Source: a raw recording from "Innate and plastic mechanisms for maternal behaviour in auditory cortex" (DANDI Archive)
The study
The authors image calcium in excitatory or inhibitory neurons of the auditory cortex of female mice during pure tones, pup distress calls and tempo-morphed calls. They ask how much cortical sensitivity to pup calls is innate, and how pup experience and oxytocin shape it.

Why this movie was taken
It is one of many recordings made before and after virgin females were co-housed with a mother and litter; nobody chose it for what it shows. Mouse NV60 (C57BL/6) was co-housed while slowed pup calls were played, and imaged 24 h after she first retrieved pups. Calls with changed inter-syllable intervals were played here; the session name includes j3a, listed as a non-prototype call. Sound times are not stored. In vivo two-photon imaging of a calcium indicator (type not recorded) in excitatory neurons; a cell brightens as calcium rises with firing. One grey panel, 230 frames at 3.9 per s (58.62 s), an excerpt (raw frames 125-358 of 1659). Running mean of 5 frames (1.3 s) and spatial smoothing, so brief events are blurred; fine flickering grain is photon noise. Fixed contrast; motion and bleaching uncorrected; scale not recorded; view possibly rotated or mirrored.

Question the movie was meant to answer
Do excitatory neurons change in brightness while tempo-morphed calls are played, and if so which cells, when and how strongly?

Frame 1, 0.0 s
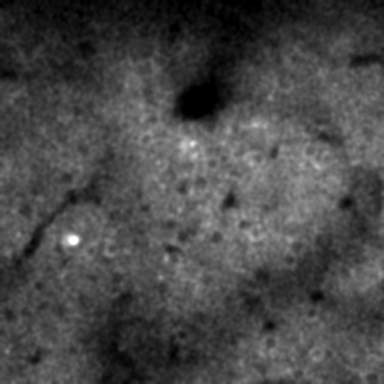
Excitatory neurons of the auditory cortex, probably in layer 2/3, receive sound-driven input from the thalamus and from each other, while local inhibitory cells keep their firing sparse and brief. Each spike opens voltage-gated calcium channels, and the indicator brightens as calcium enters, then dims over roughly a second as pumps clear it. The experiment asks whether pup calls with altered inter-syllable intervals still drive these cells in a female that began retrieving pups a day earlier, after hearing slowed calls during co-housing.

At this moment most of the population looks quiet. Many somata show only as faint rings, the cytoplasmic indicator surrounding a darker nucleus, barely above the diffuse glow of neuropil, the mesh of dendrites and axons. Blood vessels carry no indicator, so they appear as a dark branching channel and a large dark profile; surface vessels probably shade the broader dim zones. Smaller dark spots may be capillaries in cross-section or unlabelled cells. One compact soma beside the branching vessel is far brighter than its neighbours, and a small cluster below the large vessel is moderately bright. A single frame cannot separate firing from high indicator expression or a filled, unhealthy cell; only a rise and decay would show activity.

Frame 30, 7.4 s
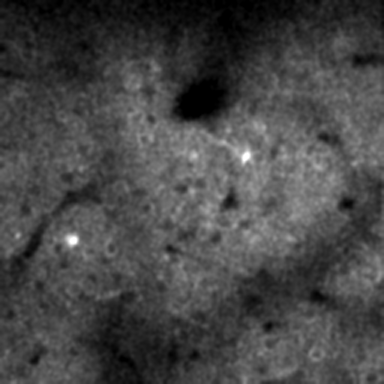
One neuron below the large vessel becomes strongly active while most of its neighbours stay near baseline. It was indistinguishable from neuropil at 4.9 s, is intensely bright by 6.1 s and remains so at 7.4 s, so calcium has risen sharply and stayed high, probably through a burst or repeated firing. A thin process running from it toward the vessel lights up too. This is probably a dendrite, where spikes spreading back from the soma can open calcium channels. Nearby capillary shadows hold their places, which argues against sideways motion, though a small focus shift could contribute.

The cluster below the vessel fades by 1.3 s, and one spot there brightens briefly near 4.9 s, so its earlier brightness was at least partly transient activity. The compact soma beside the branching vessel stays steadily bright, favouring high expression or a filled cell over brief firing. Without sound times, none of this can be assigned to a call.

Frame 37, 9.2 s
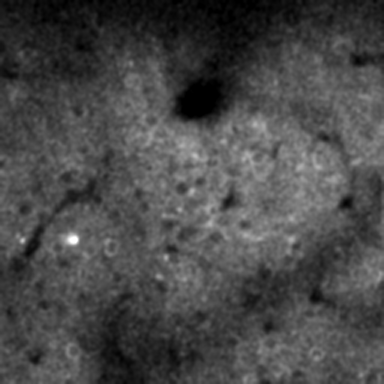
The neuron below the large vessel clears its calcium. It and its process are bright to about 8.2 s; the process is almost gone by 8.4 s, while the soma falls to about half by 8.7 s and near neuropil by 9.2 s. A thin dendrite has more membrane, and so more pumps and exchangers, per volume than a soma, so it should empty first. The bright spell lasted about 2.5 s with a brief dip near 6.9 s, which fits repeated firing or two bursts.

Small changes elsewhere leave room for a slight focus shift: a ring-shaped neuron in a distant corner appears at about 8.5 s, the ring beside the compact soma sharpens, and fine processes appear among the central cells. However, indicator-free vessels and capillaries show no clear displacement while the neuron dims, so movement alone is a poor explanation. The rings may also be resting cells that became slightly brighter.

The compact soma by the branching vessel stays bright and unchanged. Only single cells change here, so no population response to a call can be claimed.

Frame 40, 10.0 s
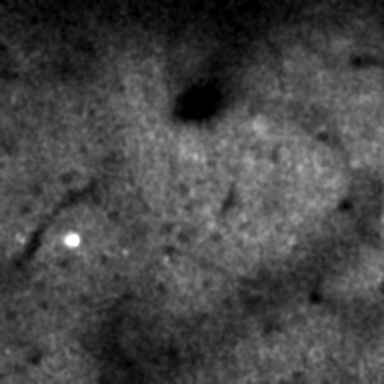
The cortex moves from about 9.5 s, and the compact soma brightens just after. The displacement is clear in indicator-free structures: the central capillary slants, small capillary shadows blur, the large vessel's shadow shifts slightly, and a thin dark line, probably a capillary running lengthwise, emerges below the central cells. The ring-shaped neuron beside the compact soma fades with them and is almost gone by 10.0 s, so it has probably left the plane.

The compact soma behaves differently. It is unchanged at 9.7 s, when the shift is well under way, then by 10.0 s its bright profile is about half as large again and much more of it exceeds the display range. A similar but smaller shift near 2 s left it almost unchanged. Calcium entry is therefore a serious possibility, although the plane may also cut it nearer its middle; a slow fall after the tissue returns would favour calcium. A small bright spot, perhaps a piece of dendrite, appears near the lost ring at the same time.

The neuron below the large vessel stays dark. Without sound times, neither change can be tied to a call.

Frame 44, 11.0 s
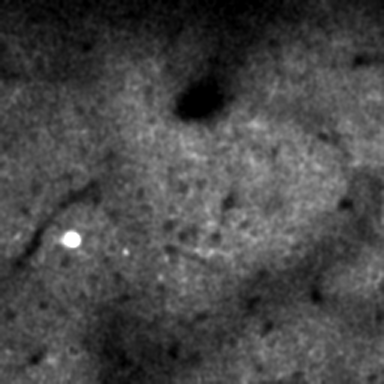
The compact soma probably fires strongly while the cortex moves and then starts back. Its bright profile keeps growing to about 10.8–11.0 s, by then more than twice its area at 9.2 s, and light just outside its core has risen by about 40%. The vessels are farthest displaced near 10.2–10.5 s and are clearly returning by 11.0 s, so its peak comes after the peak of the movement, as calcium accumulating in the cell would. The soma was already very bright, and its centre exceeds the display range, so the true rise is hidden.

By 11.0 s round dark profiles among the central cells are crisp again. These are probably capillaries in cross-section, or nuclei and unlabelled cells that exclude the indicator. A beaded bright process, probably dendrite or axon, appears beside the lengthwise capillary at that moment, and the small spot near the lost ring is bright too. Both could be calcium in neurites or neurites carried into focus.

The neuron below the large vessel stays dark. Firing coupled to a movement could come from arousal, a startle or a sound, and nothing here separates these.

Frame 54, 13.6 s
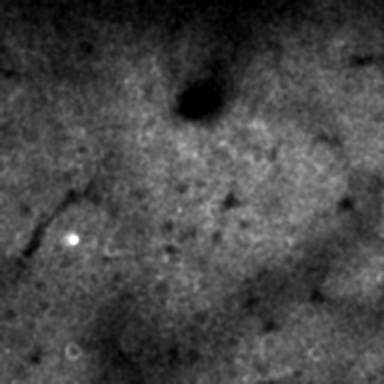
The compact soma clears its calcium over about two seconds, which makes its brightening the best case for real firing so far. The vessels are back near their earlier positions by about 11.8 s, yet over half of the soma's extra size remains then. It shrinks smoothly afterwards to a small core with a dim shoulder by about 13.3 s. A focus change alone should have ended when the tissue came back, whereas calcium removal leaves this slow tail. The cell is therefore active as well as unusually bright.

The beaded process brightens slightly at 11.5 s, holds to 11.8 s and is nearly gone by 12.3 s, together with the capillary beside it. Since that vessel carries no indicator, movement probably contributes there. The small spot beside the lost ring vanishes by about 11.5 s, and a faint partial ring returns near that place, drawn out by 13.6 s into a curved, process-like outline.

Two distant ring-shaped neurons become clearer with dim rims, so they are probably near rest. The neuron below the large vessel stays dark. No call can be linked to any of this.

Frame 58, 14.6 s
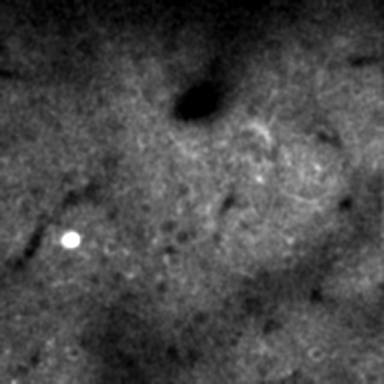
The compact soma probably fires a second time, and processes on the far side of the field light up with it. The cortex shifts again first: indicator-free vessels move from about 13.6 s, the central capillary narrows to an oblique streak and the branching vessel develops a gap. The soma is still small at 13.8 s, when the shift is already large, then by 14.1 s it is a broad, filled profile and it grows to 14.6 s. That delay repeats the sequence near 10 s and favours calcium entry over a simple change of plane.

Curved processes and small bright spots strengthen beside the large vessel at 14.1–14.6 s. These are probably dendrites or axons. They brighten while most of the field does not, so local calcium entry is plausible, although some may have come into focus. One distant ring-shaped neuron fades by 14.6 s while another stays clear.

Several elements far apart changing in the same second suggests coordinated activity around a movement, from arousal or a sound. Without sound or movement records the cause cannot be chosen.

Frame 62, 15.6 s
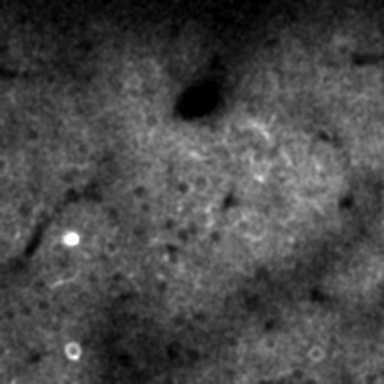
One distant ring-shaped neuron, the one that had nearly faded by 14.6 s, probably fires. Its rim is faint at 14.8 s, clearly bright by 15.1 s and brighter still by 15.6 s, strongest at one edge, while its nucleus stays darker. Indicator kept out of the nucleus would light mainly the cytoplasm as calcium enters. The other distant ring brightens only slightly, which argues against a uniform change of the field.

The tissue is returning from its shift as this happens: small dark profiles sharpen, the branching vessel's gap closes, and a thin process below the compact soma becomes clearer. Focus may therefore supply part of the ring's gain. A decay while nearby vessels hold steady would support calcium clearance.

The compact soma stays broad to 15.1 s and then narrows as the vessels return, so calcium clearance and the returning plane could both contribute. The curved processes and spots beside the large vessel are still bright. Compact soma, ring and processes are thus all bright within about a second, although averaging blurs the order and no sound times exist to link them to a call.

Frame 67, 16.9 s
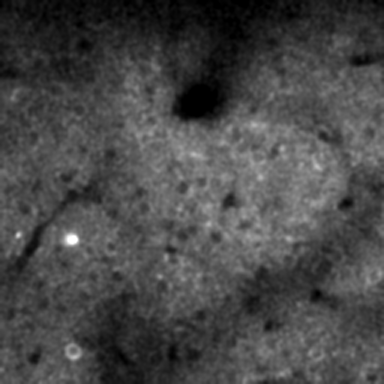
The distant ring-shaped neuron starts to lose its extra brightness in a way that supports firing. Its rim peaks at about 15.9 s, falls to some 60–70% by 16.4 s and then holds, at 16.9 s still about twice as bright as before the event. The rim has now stayed above half its peak for nearly 2 s, longer than the 1.3 s averaging window, so one or two bright raw frames cannot explain it. A partial fall followed by a plateau fits calcium clearance with some further firing.

The vessels support this reading. They are near their resting positions by about 16 s, and the central capillary keeps its triangular outline while the ring dims, so movement is a weak explanation for the loss.

The compact soma shrinks through the same interval toward its small core, as it did after its first event. The processes beside the large vessel and below the compact soma fade mainly by 15.9 s, faster than either soma, as thin neurites would. A bright spot strengthens across the branching vessel. These elements were active in one brief episode, but no call can be assigned to it.

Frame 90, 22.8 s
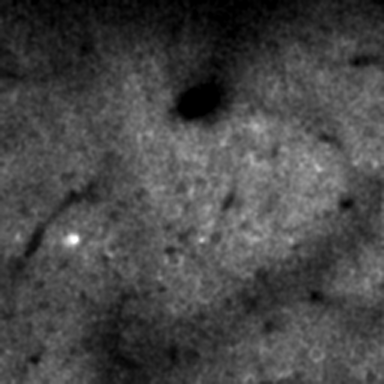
A small cluster just below the large vessel probably fires. Two adjoining spots, probably parts of one soma, are barely visible at 18.9 s, bright by 19.7–20.2 s, weaker by 20.7 s, and fade into neuropil by about 22 s. The cortex shifts briefly at about 18.7–20 s, overlapping the rise, but the vessels are steady from about 20.3 to 21.8 s, when most of the fall occurs. A decay of over a second in still tissue fits calcium clearance. This place was also bright at the start, so the same cell has probably fired before.

The ring-shaped neuron that flashed near 15 s holds its raised rim to about 17.4 s, fades by 18.2 s and is lost by 18.9 s. Most of that fall precedes the shift, so it is probably the end of its calcium signal, though a slow drift out of the plane could help. The other distant ring persists.

A further shift at about 22–23 s turns the central capillary into a thin streak and blurs its neighbours. The spot across the branching vessel comes and goes, and a new bright spot among the central cells at 22.8 s is too recent to interpret. No broad population response appears.

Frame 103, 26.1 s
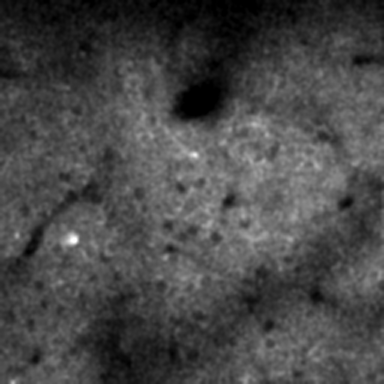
A neurite or small cell part just below the large vessel becomes bright, probably by calcium entry. The spot emerges at 24.6 s, strengthens by 25.1 s and stays bright to 26.1 s, while a thin process, probably dendrite, becomes traceable from it toward the vessel by 25.6 s. Spikes spreading into a dendrite could light both. The brief shift of the cortex ends by about 23.4 s, and the vessels then stay near their places, although unlabelled profiles among the central cells sharpen by 25.1 s, so a slight focus change is not excluded.

This spot lies beside the 20.0 s cluster, which stays dark, and matches the one that brightened briefly near 5 s. It is therefore probably a separate neurite that has lit up twice, and it leaves the earlier firing of the cluster unaffected.

A ring-shaped neuron lower among the central cells brightens at 23.3–23.8 s, then loses its outline by 24.6 s. The bright central spot seen at 22.8 s fades over the same period. The persistent distant ring is crossed by a slanting streak, probably a neurite, at 26.1 s and loses its clear outline. No population-wide call response appears.

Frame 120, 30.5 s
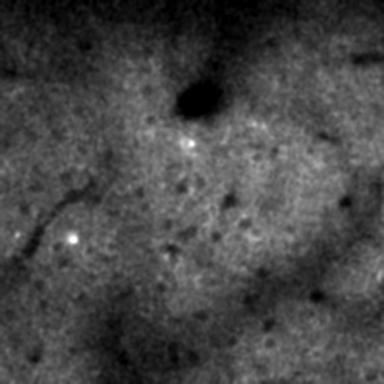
The small cluster just below the large vessel brightens again, and calcium entry is much more likely than movement. At 28.9 s the site was near neuropil level; by 29.7 s it has a bright core with a softer shoulder, it peaks at about 30.2 s and remains bright at 30.5 s. It sits where the 20 s cluster lay, so one soma is probably firing repeatedly. The central capillary and nearby unlabelled profiles change little over the rise, and no shift of the cortex like those at 10 or 22 s occurs. The cluster lies closer to the vessel than the 26.1 s spot, which had largely faded by 26.9 s, so these are probably different structures. A gradual decay with the capillary steady would complete the case.

Outlines alter slightly before this: the capillary narrows to an oblique streak by 26.9 s and thickens by 28.9 s, when a distant ring-shaped neuron is clear again. Any movement there was slow and small. A compact spot near the dim zone rises from about 28.7 s, peaks near 29.2 s and is gone by 30.5 s, probably a brief calcium event in a neurite, though averaging stretches it. No widespread call response appears.

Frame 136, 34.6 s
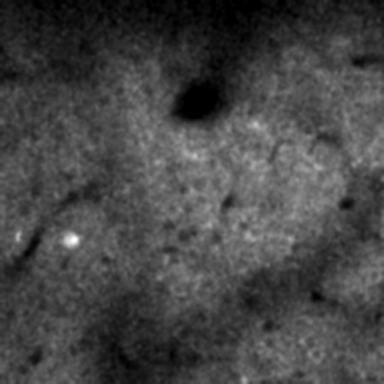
The cluster just below the large vessel gives the clearest calcium transient of a cell in still tissue. It falls by half between 30.2 and 31.0 s, leaves a soft glow to about 32.5 s and reaches neuropil level by 33.3 s, as calcium clearance after a burst would. As it dims, its outline becomes a small ring with a darker centre, so it is probably a soma whose nucleus excludes indicator. The central capillary slants during the fade but regains its 30.5 s shape by 33.3 s, when the cluster stays dim; the other vessels do not shift. Depth alone should have restored the cluster.

From about 34.1 s the cortex does move. By 34.6 s the capillary narrows, the central profiles blur, the branching vessel thins partway along, and the glow of the whole field drops slightly. The compact soma broadens but its core dims, which is what blur from movement should do. At 10 and 14 s core and surround both brightened, so this contrast strengthens the case that those were calcium events. The spot across the branching vessel returns elongated, probably a neurite re-entering focus. No population response to calls appears.

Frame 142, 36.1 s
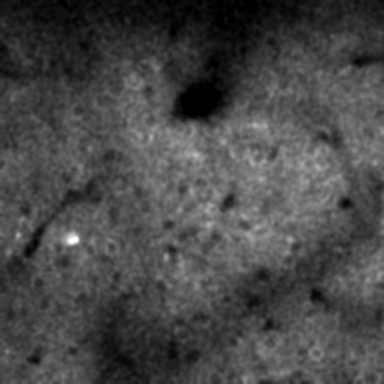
The cortex returns to its usual depth by about 35.8 s, and the neurons that come into view look quiet. Between 35.3 and 35.6 s the ring-shaped neuron beside the compact soma reappears, as it did near 9.2 and 32.5 s, and holds to 36.1 s. Its rim stays dim around a dark nucleus, without the strong rise and decay of a burst. The distant ring sharpens too, and other faint rings emerge beside the large vessel.

Vessels show the return: the central capillary thickens, the thinned branching vessel becomes continuous, and a curved capillary farther from the large vessel shortens to a compact profile. The compact soma narrows and its core regains brightness, the reverse of its change at 34.6 s, so both steps are probably blur from movement and not calcium.

The patch below the large vessel keeps a modest glow but does not regain its 30.5 s core, leaving the earlier case for calcium clearance intact. Two small spots appear nearby by 35.1 s and persist, probably neurites entering focus, although calcium entry remains possible. No call response appears.

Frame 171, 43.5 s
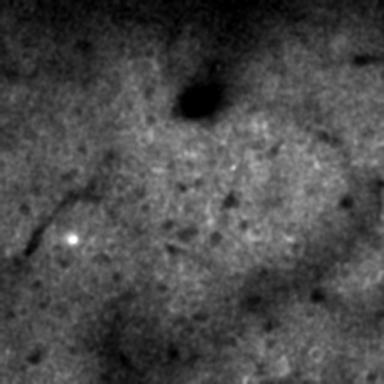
The excitatory neurons probably stay mostly quiet over these seven seconds, and the lack of flashes is informative because the tissue moves little. Only two small shifts occur, near 38–39 and 42–43.5 s, each well below those at 10 or 35 s. The central capillary becomes triangular by 37.4 s, narrows at 39.9 s as a thin lengthwise vessel emerges below the central cells, then stays triangular from 41.0 to 43.5 s. During the steadiest part, about 40–42 s, no central soma shows a clear rise and decay, and the patch below the large vessel keeps only its modest glow. Small numbers of spikes could still be missed: in other mouse cortex, population imaging detected under about 10% of single spikes in many cases (PMC8060029).

The compact soma keeps a round core, and the ring-shaped neuron beside it is lost by 43.5 s, while the persistent distant ring remains.

A tiny bright spot appears above the central capillary between 42.2 and 43.5 s, during the second small shift, and a filled patch, possibly a soma, stands out near the distant ring. Calcium entry could explain either, but without a decay, so could focus or noise. No population-wide call response appears.

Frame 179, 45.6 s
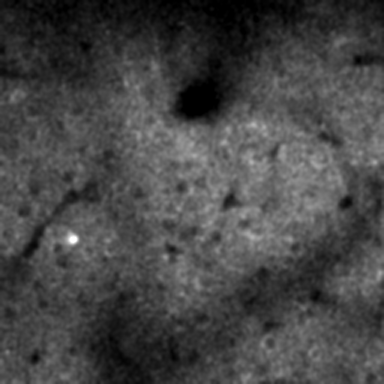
The cortex returns from its small shift by about 43.8 s and then lies still, and neither bright candidate from 43.5 s shows a decay that would clearly mark firing. The tiny spot above the central capillary is still bright at 43.8 s and gone by about 44.3 s. It appeared and vanished with the shift, so a neurite passing through focus is likely, although a very brief calcium event spread by averaging is possible. The filled patch near the persistent distant ring fades over the same step.

Unlabelled structures settle at the same time: the large dark profile among the central cells shrinks and loses contrast, the capillary below it turns from a streak into a compact profile, and a capillary below the large vessel sharpens by 45.3 s. The ring-shaped neuron beside the compact soma returns faintly by 44.3 s, and a second ring emerges near the distant one by about 44.8 s. Both keep dim rims with no flash in steady tissue, so these cells are probably quiet. The compact soma does not change. No population-wide call response appears.

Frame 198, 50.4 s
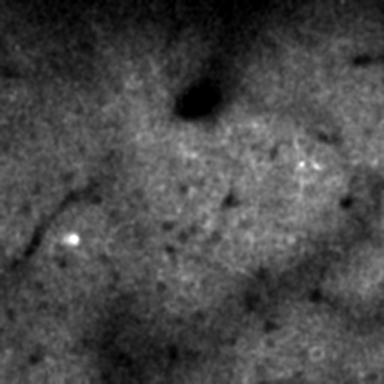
A neurite on the far side of the small capillary below the large vessel, or more than one, probably takes in calcium at the end of this interval, making it a new candidate for real activity. One small spot there grows distinct by 48.1 s and stays modest to 49.7 s. By 50.4 s it is brighter, a second, brighter spot has appeared beside it, and a thin process is traceable above and below that second spot. Spikes spreading back into a dendrite, or local synaptic input, could light spots and process together.

The central capillary keeps its triangular outline during this rise, which argues against a large focus change. Some movement remains likely: the compact soma regains its side shoulder, and one distant ring-shaped neuron fades while its neighbour stays clear. The spots' place held a dim ring-shaped soma at 45.6 s, so the plane may now cut different parts there. A gradual decay with vessels steady would support firing. No population-wide call response appears.

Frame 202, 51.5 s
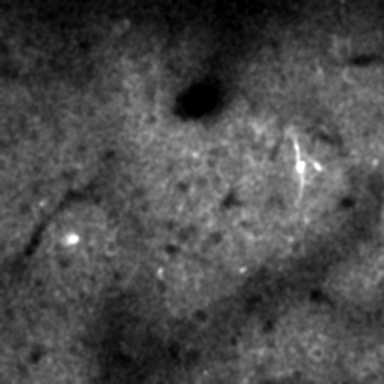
The dendrite beside the small capillary below the large vessel probably takes in a large pulse of calcium, one of the strongest rises so far. Its central swelling, the process on both sides and the neighbouring short segment brighten together by 50.7 s, strengthen to about 51.2 s, and nearly hold to 51.5 s. They probably belong to one branching dendrite, invaded by spikes spreading back from a soma or firing a dendritic calcium spike. The neuropil around it brightens too, as do small spots far away in the field, so other neurites may be active in the same second. Averaging could turn an abrupt rise into this ramp, and the swelling exceeds the display range, so its true peak is hidden.

A small shift of the cortex runs from about 49.9 to 51.3 s: the adjacent capillary lengthens by 51.2 s, although the central capillary stays triangular. The dendrite starts about half a second after the shift, and the field mostly gains light locally, whereas the clear shift at 35 s dimmed tissue broadly. That favours calcium, without excluding some help from focus. Most somata stay dim, so any response is sparse and cannot be tied to a call.

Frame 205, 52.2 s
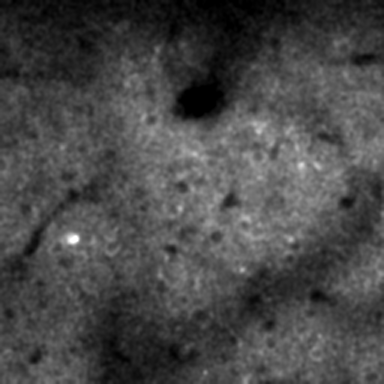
The dendrite below the large vessel loses about two thirds of its signal within about 0.7 s, probably as calcium is cleared. It dims slightly by 51.7 s and sharply by 52.0 s, and at 52.2 s faint spots remain at the swelling and the neighbouring segment. The thin process is lost before the swelling, which fits clearance, since thin dendrites have more membrane, and so more pumps, per volume.

The fall is about as quick as the rise, whereas indicators usually brighten faster than they dim; averaging over 1.3 s blurs both and could hide the difference. The small shift that preceded the rise had mostly reversed by 51.5 s, somewhat before the sharp dimming, so the dendrite does not simply follow it. Still, some structures change with it: one spot near the dim zone fades and the other weakens, the adjacent capillary becomes more compact, and partial rings sharpen beside the compact soma. A focus contribution therefore remains possible, but it is not needed to explain the event. The central capillary stays triangular. No population-wide call response appears.

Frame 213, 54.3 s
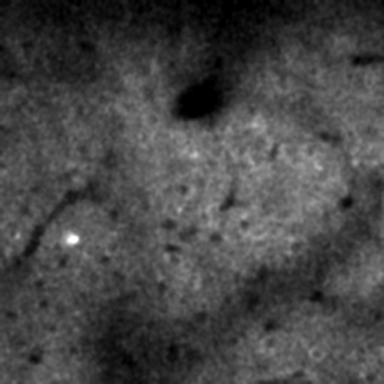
The cortex probably moves in depth again, and this overlaps the end of the dendrite's signal, so its decay cannot settle whether it fired. The swelling below the large vessel is weaker at 52.5 s and merges into neuropil by 53.0 s. That short tail fits calcium clearance, but averaging could also stretch it. The neighbouring segment keeps a faint spot, perhaps resting indicator in a neurite still in the plane.

Unlabelled structures show the movement more clearly. The central capillary, still triangular at 52.5 s, narrows to an oblique streak by 53.2 s and gains a thin extension toward the large vessel by 54.0 s, as if the plane now follows more of its length. A new dark profile emerges among the central cells by about 53.2 s and persists. The branching vessel thickens, and the partial rings beside the compact soma are lost.

The persistent distant ring stays dim-rimmed, and no central soma flashes, so no population-wide call response appears.

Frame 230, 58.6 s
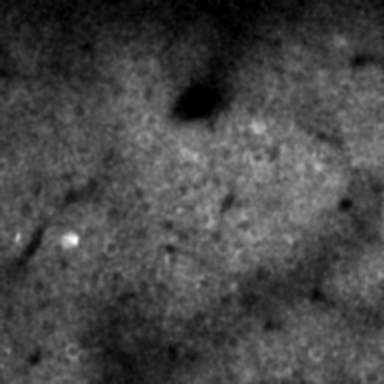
The cortex moves in depth again after about 57.2 s, and the excerpt ends during that shift without a clear call response. The compact soma stays a small core to about 57.1 s, then broadens by 57.9 s while its core dims, as it did at 34.6 s; blur from movement explains this, and it differs from the true brightening at 10 and 14 s. The neurite across the branching vessel lengthens and brightens. The vessel itself develops a gap by 58.6 s, and several unlabelled central profiles fade.

A thin bright process, probably a dendrite, crosses the central tissue at 57.1 s and has faded by 57.9 s. A rounded patch below the large vessel strengthens by 58.6 s. Calcium entry could light either, but movement overlaps both, and no decay is recorded for the patch.

Most ring-shaped neurons keep dim rims and are probably quiet. The corner neuron that flashed near 15 s becomes visible again and is still brightening in the last frames, so it may be re-entering focus or starting to fire. Across this excerpt activity is sparse, and without sound times it cannot be assigned to calls.

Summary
Excitatory neurons of the auditory cortex receive input from thalamus and from each other, while inhibition keeps their firing sparse. Spikes let calcium in, the indicator brightens, and pumps then clear the calcium. In this excerpt most somata stay as dim rings around dark nuclei, which suggests little firing, although single spikes could be missed.

A few cells do show a rise and a decay: a neuron with a process below the large vessel (about 5.4–9.2 s), the compact bright soma twice (peaks near 11 and 15 s), a distant ring-shaped neuron (15–18 s), and a soma just below the large vessel at 20 and 30 s, and probably at the start. A branching dendrite lights at 50.4–52.5 s. The 30 s event is the cleanest, because vessels around it show no shift.

The cortex also jumps briefly, at about 1.5–2.8, 9.5–11.3, 13.6–15.5, 18.7–20, 22–23.3, 34.1–35.6 and after 57.2 s, with smaller shifts near 38, 43, 50 and 54 s. These move and blur indicator-free vessels and can carry neurites through the plane, so brief spots at those times are uncertain.

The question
Excitatory neurons do change in brightness, but only a few of them, and without sound times no change can be linked to tempo-morphed calls; the absence of a link cannot be shown either. Sparse activity would be expected: in awake rat auditory cortex, sounds drive strong firing in under 5% of neurons at any instant (PMC2214813).

The strongest rises (the neuron at 6–8 s, the compact soma at 10–11 and 14–15 s, the distant ring at 15–16 s and the dendrite at 51 s) reach the display limit, so their size is uncertain. The compact soma counts as active: its light lagged the vessel shift and outlasted it by about two seconds near 11–13 s, while the shifts at 34.6 and 58 s only broadened and dimmed it. The whole population never brightens together, and overall tissue glow varies by only about 5%. Near 14–16 s, however, the compact soma, the distant ring and several processes light within about two seconds.

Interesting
1. Several events follow a cortical shift by a fraction of a second to about 1.5 s (near 10, 14–15, 19–20 and 50 s), but other shifts (near 2, 22 and 35 s) have no such flash, and the 6 and 30 s events have no preceding shift. Movement or arousal, perhaps set off by calls, might drive both shift and firing. Confidence is low. Pupil, running and sound records, with fast volumetric imaging or a calcium-independent label, would test it.

2. One soma just below the large vessel fires at 20 and 30 s, and the same place brightens in another recording of the same mouse. It may be a reliably driven cell or a spontaneously active one. I am fairly confident that it recurs, but not why. Motion-corrected traces over all 1659 frames, aligned to sound times, would tell.

3. The compact soma is far brighter than its neighbours and looks filled, yet still shows transients lasting seconds. It may be overexpressing indicator that has entered the nucleus, which is often taken as a sign of poor health. Confidence that it is unusual is high; the cause is a guess. Unsaturated traces, a depth stack and later histology for nuclear indicator would help.

